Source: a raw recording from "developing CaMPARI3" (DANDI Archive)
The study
CaMPARI is a fluorescent calcium sensor that violet light converts permanently from green to red while calcium is high. Its fluorescence also dims reversibly on binding calcium, the opposite sign to GCaMP. The authors expressed CaMPARI1 and candidate variants in mice with viral vectors and compared them by two-photon imaging of the living visual cortex.

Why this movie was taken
It is one of many recordings comparing variants. It shows CaMPARI1 variant 7, delivered by retro-orbital PHP.N-capsid virus, in living mouse phpV7-7, about 70 µm deep, excited at 950 nm. Visual stimulation was given, but its type and timing are not stored. Left: fluorescence (fixed contrast). Right: same area, fall below each pixel's 85th percentile in this clip, in noise units, 1 (black) to 17 (white); dimming appears white. Clip 0 to 59.6 s, 150 frames, 0.4 s apart, each averaging 12 raw frames, smoothed in space and time. It is a crop of the field and an excerpt, both selected using the authors' traces, so not a random sample. No motion or bleaching correction; noise mottle, tissue movement, bleaching, stray light or vessel shadows can also show. Scale not recorded; the picture may be rotated or mirrored.

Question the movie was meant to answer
Does the sensor's fluorescence change in cells of visual cortex during the recording, and if so where, when and for how long?

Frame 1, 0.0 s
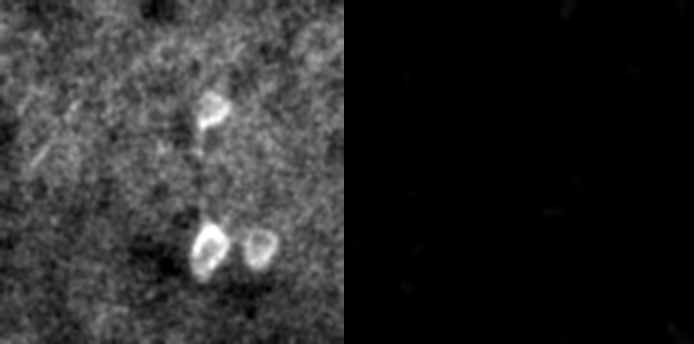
Three cells in the superficial visual cortex of a living mouse are expressing CaMPARI1 variant 7 strongly enough to stand out from the surrounding neuropil, the felt of fine dendrites and axons that also carries some sensor. Each soma is a bright rim around a dimmer centre, as expected if the sensor fills the cytoplasm and is largely kept out of the nucleus. One cell tapers into a short process pointing toward the other two, which sit side by side, and a thin neurite runs through the neuropil away from them. They are probably neurons; at about 70 µm they could be layer 1 interneurons or cells near the layer 2 border, but no marker identifies the type.

When such neurons spike, voltage-gated channels admit calcium, which binds the sensor and dims it; as pumps and exchangers clear the calcium, fluorescence recovers. The experiment asks whether activity during visual stimulation produces this reversible dimming, and in which cells.

At the start, the somata show essentially no fall below their own high-fluorescence reference, and the faint traces elsewhere match no cell. This suggests that calcium is near its lowest level for the clip. The absolute concentration is unknown, and because this clip is cut from the middle of a longer recording, the tissue had already been imaged and earlier activity cannot be excluded.

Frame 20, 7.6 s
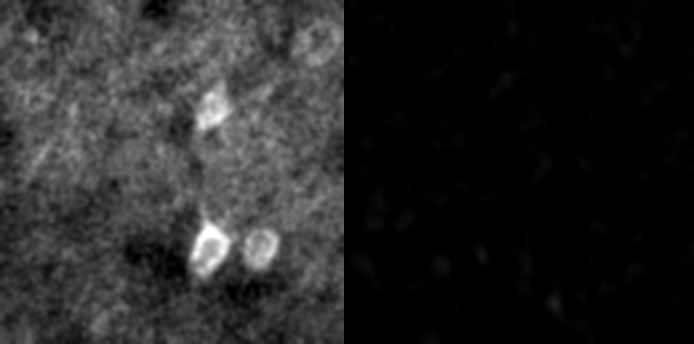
The three bright cells remain quiet for these first seven to eight seconds: their somata keep their rims bright, and each holds its contrast against the neuropil. Calcium therefore probably stays near its lowest level for the clip, with influx and extrusion in balance. Isolated spikes could still have occurred, because a small calcium transient may be lost in the sensor's noise and the averaging. Cells and neuropil do fade together by about 2%, too little to register as a fall from each pixel's reference. Slow bleaching, a slight drift or a tissue-wide change could cause it, but it singles out no cell.

By 7.6 s, weak patches of apparent dimming are scattered through the neuropil, the strongest just beyond the larger of the paired cells. They outline no soma or neurite and are most likely noise or slight tissue movement, not a response. The larger paired cell sends a fine process toward the solitary cell, whose own processes come and go, probably through small focal shifts. A fourth, dimmer ring-shaped cell near the field's edge becomes easier to see, probably for the same reason.

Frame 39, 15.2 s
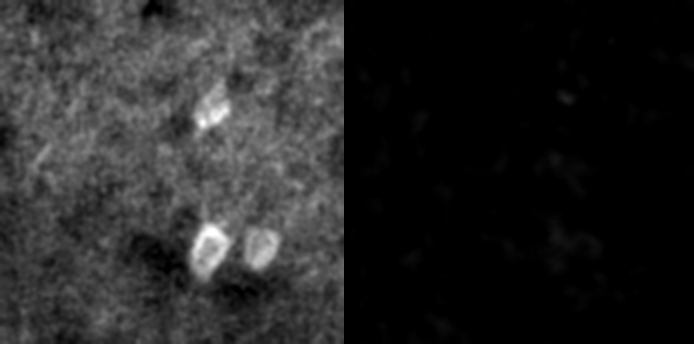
The three bright somata stay close to their resting state until about 10 s, then lose a little brightness together, a first and still doubtful hint of calcium rising. From about 11 to 15 s each loses roughly a tenth of its contrast against the neuropil. In the noise-scaled view this is weak dimming that falls repeatedly on the larger paired cell from about 11 s, and by 14 to 15.2 s touches the upper part of the solitary cell and the near edge of the smaller paired cell. If real, it would mean low-rate spiking has begun to bring in calcium slightly faster than pumps and exchangers remove it, perhaps in all three cells.

The fall is barely stronger than the scattered neuropil mottle and covers patches rather than a whole soma. Fine neuropil structure also loses contrast near 12 s, but is sharp again by 14 s while the somata remain dimmer, so a brief focal shift explains only part of it. The solitary cell's lower rim stays bright and the faint fourth cell fades and returns, so a response is not established. A fuller, sustained fall across a soma would favour activity.

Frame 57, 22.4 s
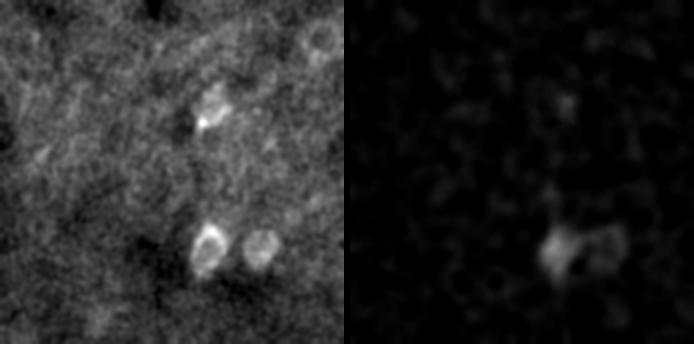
The larger paired cell now shows a sustained fall in CaMPARI fluorescence, the first change likely to be a calcium response. Its soma recovers only partly from the earlier hint, at 15.6 to 17.6 s, dims again by 18.8 s, over most of its body by 20 s, and more strongly through 22.4 s, when it has lost about a quarter of its starting contrast. A build-up over about four seconds suggests repeated spiking, with calcium entering faster than it is cleared, though slow sensor kinetics could also contribute; calcium-bound CaMPARI1 unbinds at about 0.3 per second when purified (PMC6202339), and variant 7 may differ.

The smaller neighbour actually dims first, in a weak ring at 16.4 to 17.2 s, and then less steadily: visible at 20 s, faint at 21.2 s, back at 22.4 s. Shared input could explain the pairing, but so could slight tissue movement, especially as the fourth cell's ring sharpens by 22.4 s. The solitary cell shows only a small patch. The neuropil has faded by only 2 to 3% since the start, so general bleaching cannot account for the larger cell's fall.

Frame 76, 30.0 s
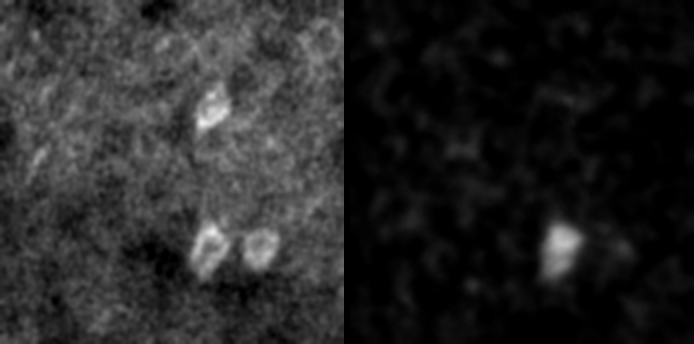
The larger paired cell is now in a prolonged calcium elevation, and it appears to have just received a fresh surge of entry. Its CaMPARI dimming, continuous since about 19 to 20 s, strengthens at 24.8 s and eases from 26.4 to 28.8 s without returning to rest. By 30.0 s, within about 1.2 s, it reaches its strongest level so far, covering the whole soma as the rim visibly loses brightness; the cell has lost about a third of its starting contrast. Probably spiking slackened, letting pumps and exchangers catch up partly, and then a new burst outpaced them. Slow calcium release from the sensor could also help bridge the lull.

The smaller neighbour dims moderately but unsteadily, by up to a quarter of its contrast near 26 s. It looks weaker partly because falls are shown relative to noise, which favours the brighter cell. It recovers by 28.8 s and has barely begun to follow when the larger cell surges, so at this moment the two are not tightly coupled. That favours a cell-specific response in the larger cell over the shared movement considered earlier. The solitary cell holds steady through the surge, and the neuropil shows only a slow fade of about 3% overall, too small and gradual to explain it. Without stimulus timing, a visual cause cannot be assigned.

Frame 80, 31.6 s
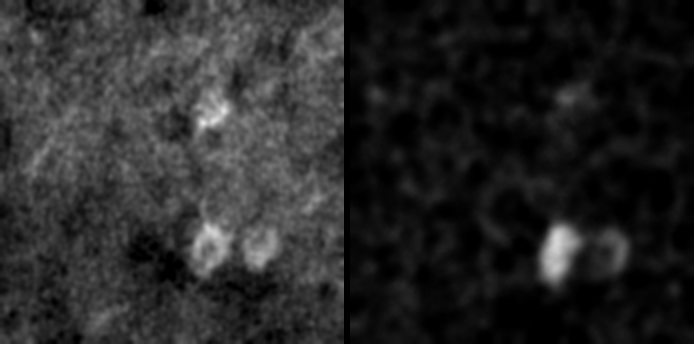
The larger paired cell holds its calcium high, with entry and clearance probably near balance. The CaMPARI fall deepens slightly after 30.0 s, then levels off from about 31.2 s across the whole soma. Continued spiking would explain this plateau, although slow calcium unbinding could prolong it.

The smaller neighbour now follows about a second behind, from a faint arc at 30.4 s to an incomplete ring at 31.6 s that is strongest on the side away from its partner. A ring fits calcium binding sensor in the cytoplasm around a sensor-poor nucleus. The response looks weaker than its partner's in noise units, but by 31.6 s the neighbour has lost almost as large a fraction of its contrast. That leaves room again for shared input, which the previous note favoured less.

Movement remains a serious alternative. By 31.6 s the fine neuropil structure has lost some contrast, the solitary cell has dimmed in its upper part and the fourth cell's ring has faded, as a focal shift would produce; a one-sided rim can arise the same way. The larger cell's fall began before these changes, fills its soma and keeps the soma's own pattern, so it is less easily explained so.

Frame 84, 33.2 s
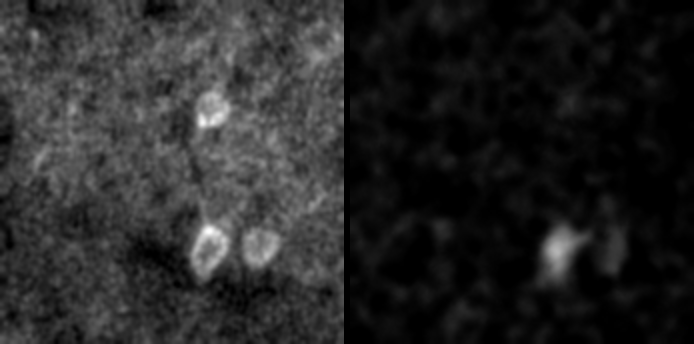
The larger paired cell is coming down from its plateau, probably because spiking has eased and pumps and exchangers are now removing calcium faster than it enters. Its CaMPARI dimming weakens steadily from 32.0 to 33.2 s as the rim regains brightness, but a clear fall remains, so calcium has probably not returned to rest.

Part of this recovery may be refocusing. Over the same 1.6 s the solitary cell's upper half refills into a complete ring, the smaller neighbour's dimming fades from a partial ring to a weak patch, and the fine process from the larger cell reappears. Three cells sharpening together suggests the tissue moved back into plane. That weakens the earlier idea that the neighbour was starting its own response. The larger cell's remaining fall is now strongest over its centre, where a sharper focus would also darken the sensor-poor nucleus, and the small spur toward the neighbour may be an edge shift or a dendrite. Its earlier, much longer dimming still favours calcium.

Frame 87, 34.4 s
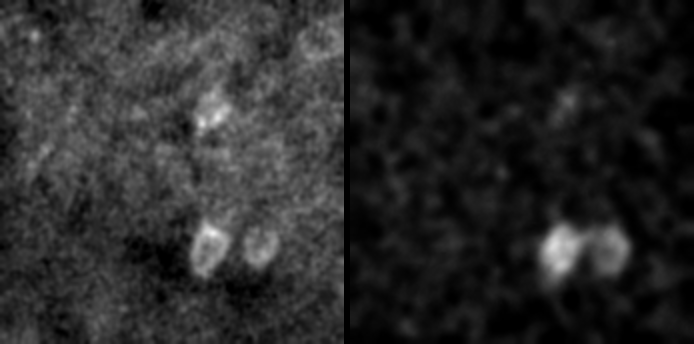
The larger paired cell's recovery was only a lull: calcium is probably rising again, and its neighbour now dims with it. The larger soma's CaMPARI fall starts to strengthen by 33.6 s and spreads from its centre over most of the cell by 34.4 s. The smaller cell goes from a weak one-sided patch to a nearly complete ring with a less dimmed centre, as calcium binding to sensor in the cytoplasm around a sensor-poor nucleus would produce. Renewed spiking in both cells, perhaps from shared input, would fit, and it restores some support for a response in the neighbour, which the last note doubted.

Movement still contributes, however. From 34.0 s the solitary cell again loses brightness in its upper part, with only a faint, patchy fall, while the fourth cell's ring sharpens and the fine process fades. The dimming that bridges the pair may be a neurite, edge displacement or smoothing. Whether the neighbour's ring persists will help separate activity from refocusing.

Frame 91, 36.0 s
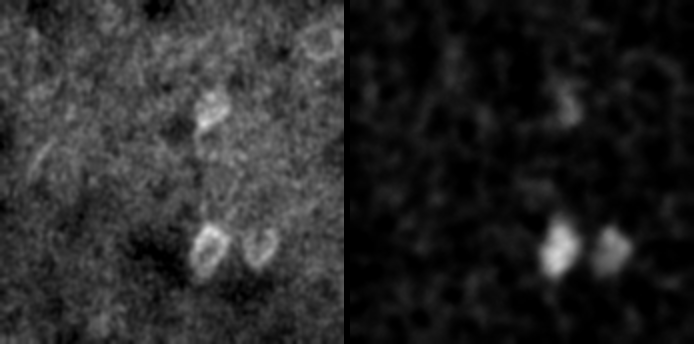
Both paired cells reach a shared trough in CaMPARI fluorescence and then begin to recover, the strongest sign so far that the smaller neighbour responds too. The larger cell's fall is deepest at 34.8 to 35.2 s. The neighbour's spreads from a ring across its whole soma and is the greater change of the two: it loses about a third of its contrast within 2 s, against about a tenth for the larger cell, which was already dimmed. By 36.0 s both ease, the neighbour more in noise units. A brief spiking burst in both, from shared input, would fit, with the larger cell probably still firing or clearing calcium more slowly.

The solitary cell joins at the same moment, dimming over most of its soma and losing nearly a quarter of its contrast by 35.2 s, so it may share the input. However, the whole field dips here: the neuropil falls briefly by about 2% and fine structure loses about 14% of its contrast. Movement, or activity in the neuropil itself, therefore contributes to this sharp trough, probably to most of the larger cell's small extra fall. The neighbour and solitary cell exceed it. The fourth cell's ring stays visible, which argues against a large focal shift. The bridge between the pair disappears by 35.2 s while both somata remain dimmed, making an active connecting neurite unlikely.

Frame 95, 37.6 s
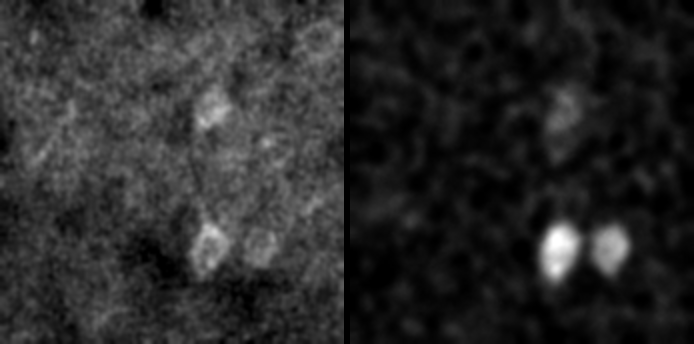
Calcium is probably rising again in both paired cells, so the recovery noted at 36.0 s was only a brief lull. Their CaMPARI fall changes little until 36.4 s, then the neighbour's begins to deepen at 36.8 s. Both dim further by 37.2 s, and the larger cell makes its sharpest step by 37.6 s, with the fall filling each soma and the neighbour's rim fading into the neuropil. A second joint rise within a few seconds strengthens the case for shared input driving renewed spiking, with calcium added before pumps and exchangers had cleared the last load.

The solitary cell's faint fall spreads from its body into its tapered lower end by 37.6 s, where the rim had stayed bright before. This could be a weak response, but the tissue has also shifted in focus: the fourth cell's ring fades and partly returns, and more of the neuropil neurite comes into view. Movement may therefore exaggerate the pair's dimming too, though it less readily explains such strong, whole-soma falls.

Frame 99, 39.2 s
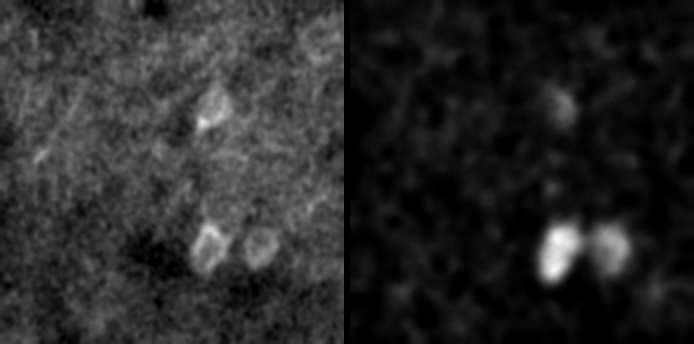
Both paired cells pass a joint calcium peak, the deepest of the recording so far, and begin to clear it. The CaMPARI fall is deepest at about 38.0 to 38.4 s: the larger soma has lost about 43% of its starting contrast against the neuropil and the neighbour about 55%. Both ease by 39.2 s as their rims regain brightness. The neighbour fades more, leaving its fall strongest along the upper and outer rim, whereas the larger cell stays dimmed throughout, now about 19 s after its response began. Probably a shared burst ended, with pumps and exchangers lowering calcium while continued spiking or a larger load holds the bigger cell up.

The solitary cell's fall also peaks around 38.0 to 38.4 s, at about a third of its starting contrast, then leaves its tapered end and shrinks to one side of the soma. It has now stayed low for over 4 s and twice deepened in step with the pair, so a weaker response is likely though not certain. Focus or a field-wide change still contributes: the fourth cell dims briefly at the same moment, and fine neuropil structure is down by about 15%. Those losses are much smaller than the solitary cell's or the pair's.

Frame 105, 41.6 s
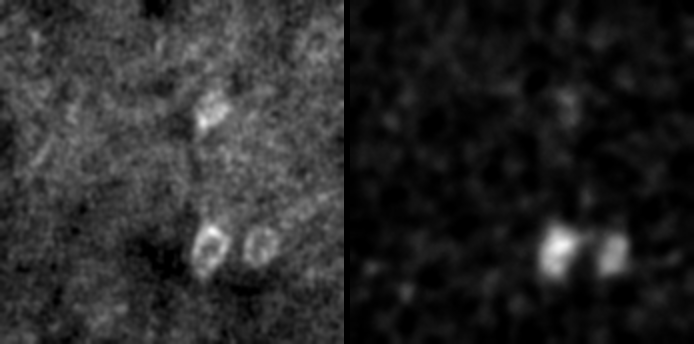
The larger paired cell holds its calcium high for another second or two, then starts to clear it, probably as spiking slackens and pumps and exchangers gain ground. Its CaMPARI fall stays strong across the soma to about 40.8 s, then eases through 41.6 s as the rim brightens. It remains well short of rest, over 21 s after the response began.

The neighbour follows a different course. Its fall thins to an outer arc by 40.0 s, then fills in again by 40.8 to 41.6 s while the larger cell recovers. Shared input may have driven the earlier joint peaks, but each cell's own firing or clearance probably shapes what follows. The sharpening of the neighbour's and fourth cell's rings, however, means refocusing could contribute.

The solitary cell is recovering slowly. Its fall breaks into faint patches, yet the soma as a whole remains about a quarter below its starting contrast while fine neuropil structure is down by less than a tenth. That fits calcium lingering from the earlier peaks in this cell too, though less securely than in the pair. A faint streak above the pair at 40.4 to 40.8 s could be a dendrite, but it is too brief and weak to separate from movement.

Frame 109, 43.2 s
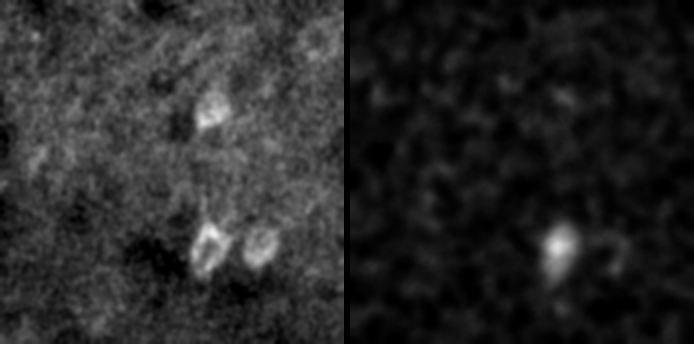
The two paired cells now separate: the smaller neighbour drops almost to rest while the larger cell keeps a high, slowly falling calcium. The neighbour's CaMPARI fall is still whole-soma at 42.0 s, loses most of its strength by 42.4 s, and is only a faint outer arc by 42.8 to 43.2 s as its soma brightens. Its spiking has probably paused, leaving pumps and exchangers unopposed. Purified CaMPARI1 releases calcium with a time constant of about 3 s (PMC6202339), so recovery within one to two seconds implies that variant 7 unbinds faster, that conditions in the cell speed release, or that movement helps. Either way, slow unbinding alone, suggested earlier, would not explain the larger cell's 23 s of dimming; continued firing or slower clearance there is more likely.

Refocusing seems a minor part of the neighbour's recovery: its centre fills in and the nearby neurite fades, but fine neuropil contrast hardly changes as the soma brightens. The larger cell's remaining fall narrows toward its centre as its rim brightens, so part of that may reflect the sensor-poor nucleus coming into plane. The solitary cell continues its slow recovery, with only a small, weak patch left.

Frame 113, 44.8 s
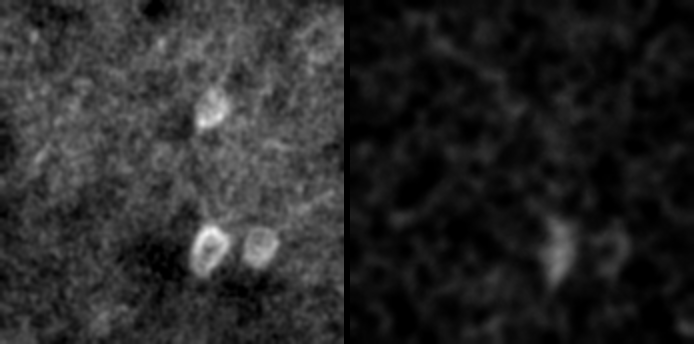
The larger paired cell is now clearing most of its remaining calcium, probably because its spiking has slackened enough for pumps and exchangers to outpace entry. Its CaMPARI fall weakens with each frame from 43.2 to 44.8 s, and the soma regains a bright, closed rim. A weak fall persists along the cell's length, mainly on the side facing its neighbour, so it is not fully at rest. This decline, under way since about 41 s, is slower than the neighbour's drop, which fits a larger calcium load or some continued firing. Earlier lulls reversed, so the episode may not be over.

The central fall flagged at 43.2 s as possibly the nucleus coming into focus fades along with the rest, making that explanation less likely.

The neighbour's faint arc becomes a weak, incomplete ring by 44.8 s, too slight to call renewed activity. The plane is still shifting: the larger cell's fine process fades while the neuropil neurite reappears. The solitary cell loses its last small patch and looks quiet.

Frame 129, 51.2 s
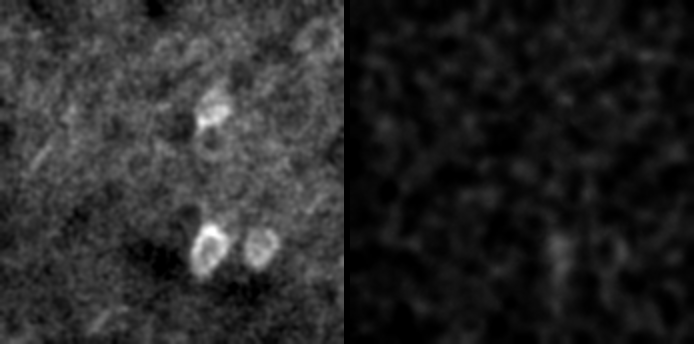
The larger paired cell has nearly finished its calcium episode, with a slow tail rather than a new surge. Its weak CaMPARI fall declines only slightly from 44.8 to 48.0 s, is fainter by 49.2 s, returns slightly at 50.0 s and is only a faint strip by 51.2 s. Low-rate spiking probably kept a little calcium entering until pumps and exchangers caught up; calcium taken up by mitochondria and released slowly, which shapes such transients in chromaffin cells (PMC3970745), could also prolong the tail. The soma regains a bright, closed rim after almost 30 s, so most of the dimming was reversible, as calcium unbinding predicts and bleaching or permanent photoconversion would not. The part not recovered, about a seventh of its starting contrast, is close to what the other bright cells and the fine neuropil structure have also lost. It is therefore probably a slow field-wide fade, from bleaching or drift, rather than calcium.

The neighbour shows only a faint, intermittent arc, too weak to be a response, and the solitary cell's patch at 46.0 s does not last. The larger cell's fine processes come and go and a dim ring appears beside the solitary cell, so focus is still drifting and could account for the last traces.

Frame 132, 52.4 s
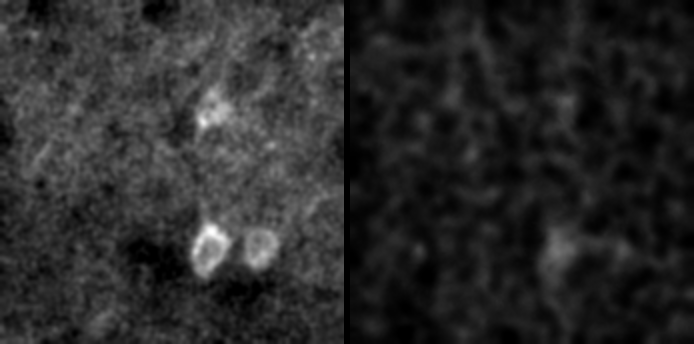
The larger paired cell dims slightly again, but a change across the tissue explains this better than fresh calcium entry for now. Its CaMPARI fall widens from a faint strip to a weak patch over much of the soma, strongest in the upper part, by 52.4 s. A few spikes adding calcium before pumps and exchangers had cleared the rest would fit, but the fall is far weaker than at the earlier peaks and the rim stays bright and closed.

Over the same 1.2 s the solitary cell and the smaller neighbour each lose about a tenth of their contrast, more than the larger cell does, and the solitary cell breaks up. The dim ring beside it disappears, the neuropil neurite fades, and faint apparent dimming rises across the neuropil as its fine structure softens. Tissue movement is therefore the likelier common cause, though a weak shared input cannot be excluded. The weak band reaching the neighbour does not fill its soma. A stronger, whole-soma fall in the larger cell that outlasts these changes would favour renewed spiking.

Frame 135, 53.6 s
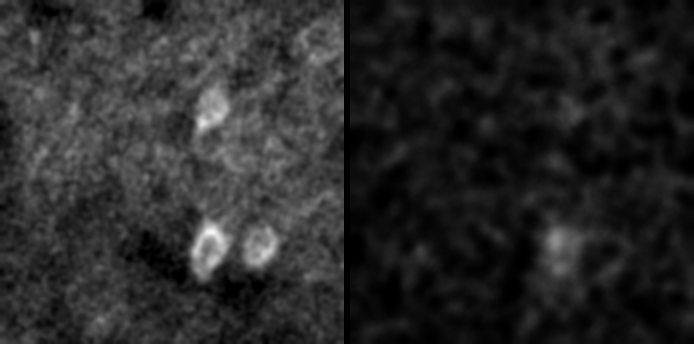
The larger paired cell may be taking in a little calcium again, perhaps through a modest return of spiking. Its CaMPARI fall strengthens slightly to 53.6 s and gathers over the upper and middle soma, though it stays well below the earlier peaks. Meanwhile the smaller neighbour regains its brightness, the fourth cell's ring reappears and the neuropil mottle subsides. The tissue seems to be returning toward focus, so the movement blamed in the last note should have lessened the larger cell's fall if it were the only cause.

The case is still modest. The cell is only about a twentieth dimmer than at 51.2 s, and the solitary cell has hardly recovered either, so the persistence is not unique to one soma. Refocusing could also add to the larger cell's central fall: the rim stays bright while the centre looks darker, as when a sensor-poor nucleus comes into plane. A fall reaching the rim would be stronger evidence for calcium.

The neighbour shows a thin, incomplete ring at 52.8 to 53.2 s that is fading by 53.6 s. That is too weak and brief to establish shared activity.

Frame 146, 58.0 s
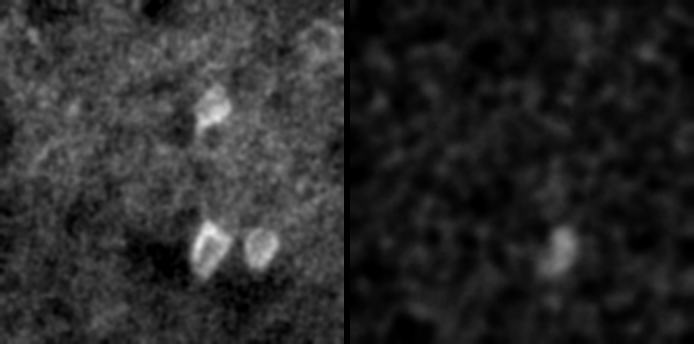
The larger paired cell probably stays in a small second calcium elevation, with spiking briefly slackening and then resuming. Its CaMPARI fall weakens by 54.4 to 55.2 s, spreads across the soma to its upper shoulder by 56.0 to 56.4 s, is strongest near 56.8 s and persists at 58.0 s, still far short of the earlier peaks. Reaching the shoulder meets part of the test set at 53.6 s, and several seconds of dimming favour calcium entry over a single focal shift.

Around 56.4 to 57.2 s the other two cells dip as well. The neighbour, which had regained its brightness, briefly loses almost a fifth of its contrast, seen as a weak outer arc and then a small patch, and the solitary cell loses about a tenth some 0.4 s later; both return by 58.0 s. Fine neuropil structure hardly changes meanwhile, so a brief shared input is possible, although these dips are near the limit of each cell's noise. Only the larger cell's fall lasts.

By 58.0 s that fall has narrowed to a crescent through the centre and the side facing the neighbour. Calcium need not differ within the soma: the cell looks more angular with a wider dark centre, and the solitary cell has changed outline too, so refocusing probably shapes this pattern.

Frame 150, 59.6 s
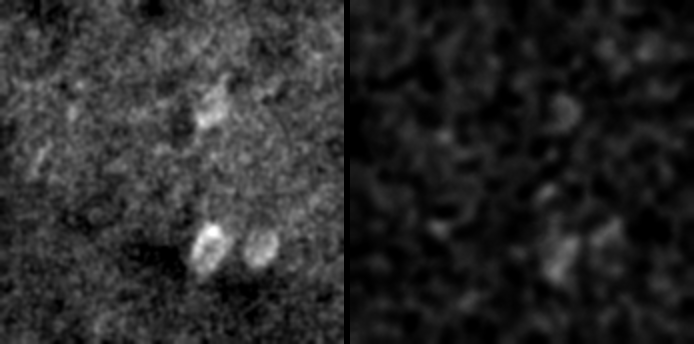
The larger paired cell is probably clearing the calcium of its second, smaller episode as spiking slackens again. Its CaMPARI fall briefly spreads from the crescent over more of the soma at 58.4 s, then weakens to a faint strip by 59.6 s, so the clip ends before full rest.

Part of this decline may be refocusing: the soma becomes rounder with a brighter upper rim, and the fourth cell's ring fades. The crescent over the solitary cell and the arc on the neighbour's upper side appear as those cells lose brightness on the same sides. They are probably movement, with less averaging at the clip's end making the mottle grainier.

Overall, the larger cell gives the convincing response, about 30 s long from roughly 19 s; its return after 52 s is small and less certain. The neighbour dims unsteadily from about 16 s and probably responds strongly from about 34 to 43 s, when it loses an even larger fraction of its contrast than its partner. The solitary cell probably shares those seconds more weakly. Brief field-wide dips exaggerate the sharpest peaks. A visual cause cannot be assigned.

